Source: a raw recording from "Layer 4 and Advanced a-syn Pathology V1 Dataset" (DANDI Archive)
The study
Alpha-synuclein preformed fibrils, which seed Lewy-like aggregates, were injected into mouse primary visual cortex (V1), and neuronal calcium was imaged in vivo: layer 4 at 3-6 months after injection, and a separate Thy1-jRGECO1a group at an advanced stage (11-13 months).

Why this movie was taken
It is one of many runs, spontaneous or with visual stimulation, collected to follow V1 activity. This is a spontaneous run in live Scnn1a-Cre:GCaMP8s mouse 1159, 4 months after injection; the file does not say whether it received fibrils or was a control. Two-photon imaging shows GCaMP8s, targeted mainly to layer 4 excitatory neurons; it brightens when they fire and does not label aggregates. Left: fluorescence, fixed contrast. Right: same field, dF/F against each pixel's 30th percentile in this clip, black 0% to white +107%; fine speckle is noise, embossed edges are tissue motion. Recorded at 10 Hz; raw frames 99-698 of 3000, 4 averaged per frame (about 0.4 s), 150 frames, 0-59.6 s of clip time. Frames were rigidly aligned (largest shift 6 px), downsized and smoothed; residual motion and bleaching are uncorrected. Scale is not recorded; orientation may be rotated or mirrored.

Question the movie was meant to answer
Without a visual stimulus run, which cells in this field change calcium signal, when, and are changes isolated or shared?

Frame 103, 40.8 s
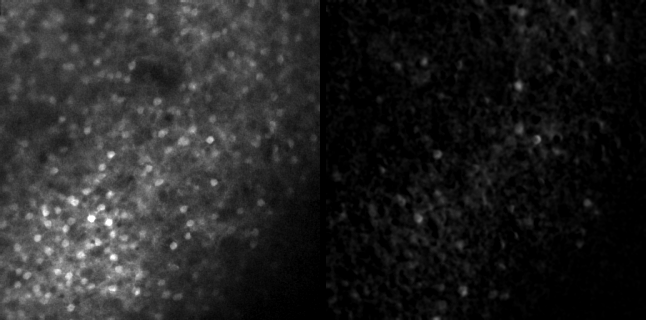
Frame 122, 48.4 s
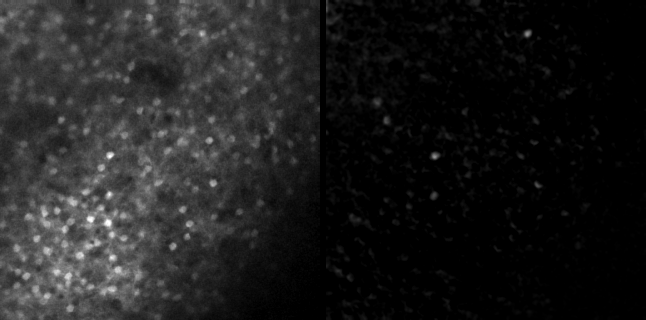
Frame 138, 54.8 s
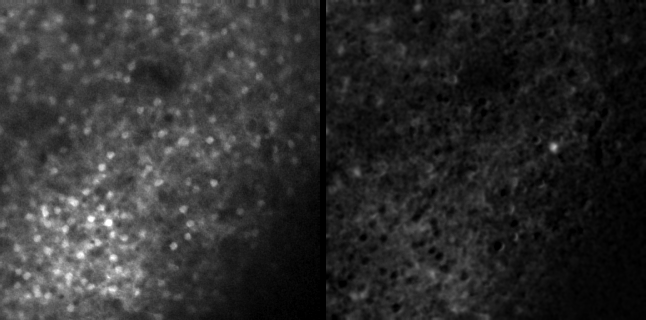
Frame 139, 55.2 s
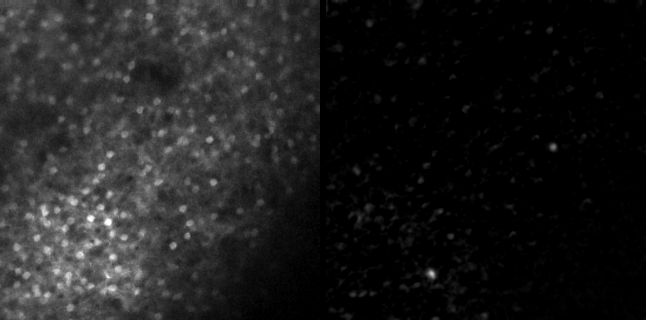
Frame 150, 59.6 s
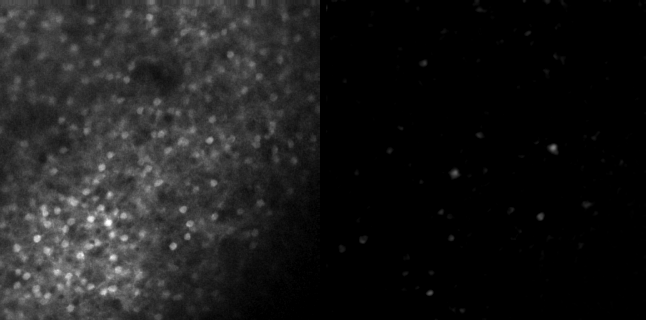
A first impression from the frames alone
A weak neuropil rise seems to change place, from mid-field into the bright group. Frames: at 49.2 s the raised haze lies mainly in the mid-field and toward the tissue beyond the dark patch, and the lower bright group is weak. By 50.8 s the haze is concentrated in the bright group with a fairly clear upper limit, and the mid-field has faded. The weak rise at 40.8 s also forms an oblique band rather than an even veil. This does not fit the notes' reading that shared rises spread in similar proportion everywhere. Known: spontaneous cortical activity can travel or stay local. Inference: weak events may be local or moving, and strong ones may fill the field. Uneven tissue tilt or local focus change could mimic this, because the field is not flat in brightness.

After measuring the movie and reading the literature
One shared brightening, uneven as it starts and ends
In this one event, a faint glow that seemed to travel across a patch of mouse visual cortex was mostly a shared brightening that peaked in the same 0.4-second frame in all 36 areas measured, with one region slightly stronger early and another fading slightly later.

Two tests the claim needs could not be run: raw 10 Hz timing, since each frame averages four raw frames, and depth motion, since one plane cannot measure it. One test went against a broad claim: all 36 tiles peak in a single frame in only 5 of 14 events in this clip and 13 of 69 over six movies. The conclusion is therefore limited to this event.

The first reader saw weak neuropil brightening in mid-field at 49.2 s and in the bright soma group at 50.8 s, and suggested a local or moving event. Frames between those times change the reading. At frame 127 every soma-masked tile is 17-24% above its local baseline, and 36 of 36 tiles peak there. The signal does not leave one place and arrive in another at 0.4 s resolution.

The unevenness is nevertheless seen. Bright-minus-mid contrast is -2 to -3% on the rise (frames 124-125), about +1% at the peak and +6% on the decay. Disjoint halves of the pixels agree, somata follow (r 0.88), and the reversal survives a plausible dark-level error. Tile centroids are also slightly later in the bright group. The 40.8 s oblique band is a real residual of a few percent. One shared component carries 90% of tile variance, so "similar proportion everywhere" is approximate.

Could processing have produced it? The right panel is clipped at zero against a whole-clip baseline and exaggerates small differences, but a purely shared signal passed through it does not reproduce them. A delay along x, same sign in six of six movies though not always significant, hints at line scanning; imposed lags to 0.3 s explain less than half of the late contrast and almost none of the early one. In-plane motion predicts 0.1-0.3%. Displacement and sharpness predict none of the contrast, but the positive control was weak. Averaging could hide travel faster than 0.4 s.

The event is near the edge of ordinary: 4.8% of four-frame swings are as large. Bright-group-later held in 6 of 14 events here and 8 of 12 in another run from this mouse, no better than shifted data, and no movie shows a fixed order.

The record reports no neuropil timing, and no paper was found. Nearest opened is PMC5519560 on highly shared V1 neuropil. The cause of the local remainder is untested, and with injection status unstated nothing here bears on alpha-synuclein.

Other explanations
1. Uneven focus or tissue tilt in depth: about 0.2. Sharpness at 124-128 is 0.89-1.03 of median, lowest around 127, which may only reflect added haze. Sharpness predicts contrast of +0.4/+0.9% at 124/128 against -2.5/+5.4 observed. Depth motion cannot be measured from one plane.

2. A true travelling or sub-0.4 s wave, mid-field to bright group: about 0.07. For: later centroids, later decay; 56 of 69 events are not fully peak-aligned. Against: 36 of 36 tiles peak together here; no fixed order.

3. Display only (clipping plus uneven decline): about 0.06. A separable model gives display-scale bright/mid 1.1/0.3 at 124 and 3.5/2.5 at 128, against 0.3/1.9 and 6.8/1.0 observed. It exaggerates but does not create the difference.

4. Line-scan delay: about 0.03 as whole cause. Fitted slope along x has the same sign in 6 of 6 movies (-0.12, -0.09, -0.03, -0.08, -0.08, -0.30 s across the field), but two are within error of zero and one is too large; scan direction is inferred. Imposed lags of 0.1, 0.2, 0.3 s give detrended contrast 0.0, -0.1, -0.3% at 124 and +1.0, +1.8, +2.5% at 128, against -2.5 and +5.4, without improving the fit. It could contribute part of the late-frame difference.

5. In-plane motion: about 0.02.

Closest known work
Nearest opened: PMC5519560 (passages): mouse V1 layer 2/3 neuropil; patch-to-patch noise correlations about 0.82 lightly anaesthetised, 0.67 in quiet wakefulness, falling about 11% by 200 um. Same: highly shared neuropil with gentle spatial decay. Differs: visually driven noise correlations, layer 2/3, no single-event sequence. Its Figure 4 caption suggests the closest plot; not viewed. Left as new: only a layer 4-targeted, spontaneous example with an uneven rise and decay.

PMC10015011 (opened, passages): voltage imaging in mice; fewer large plane and standing waves, more local patterns on waking. Same: near-synchronous and local patterns coexist. Differs: voltage, cortex-wide, 150 Hz.

PMC9950142 (opened, passages): neuropil calcium follows LFP and Up/Down states in anaesthetised somatosensory cortex. Differs: no within-field timing in the passages read.

PMC8643497 (opened, passages): striatal fibril-seeded mice, S1 layer 2/3; higher activity and whisking-related correlation. Differs: cells; no neuropil-wave result in the passages read.

PMC8632658 (opened, passages): two-photon voltage/calcium with LFP; mentions propagating waves, no comparable within-field map in the passages.

PMC7835516 and PMC5401891 (not opened; abstract openings): local asynchrony within rapidly spreading burst suppression; slow-wave motifs changing with arousal.

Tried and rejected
First local shift script failed and was rewritten; an imposed shift of 1.5, -0.7 px was recovered as 1.54, 0.80 in size. Displacement, sharpness and global-lag predictors of the leading local mode: CV R2 at most 0.03; for the contrast itself, all negative, with a weak positive control (R2 0.32). Row versus column noise was too weak to identify the scan axis. Motion shear suggests a slow scan along x in the main movie (left-right 0.18/0.16 px, top-bottom 0.05/0.04) but not in every movie. Fixed order around peaks: not found. A general single-frame peak: rejected, 13 of 69 events. Not testable: raw 10 Hz timing, all 3000 frames, depth motion, dataset controls.

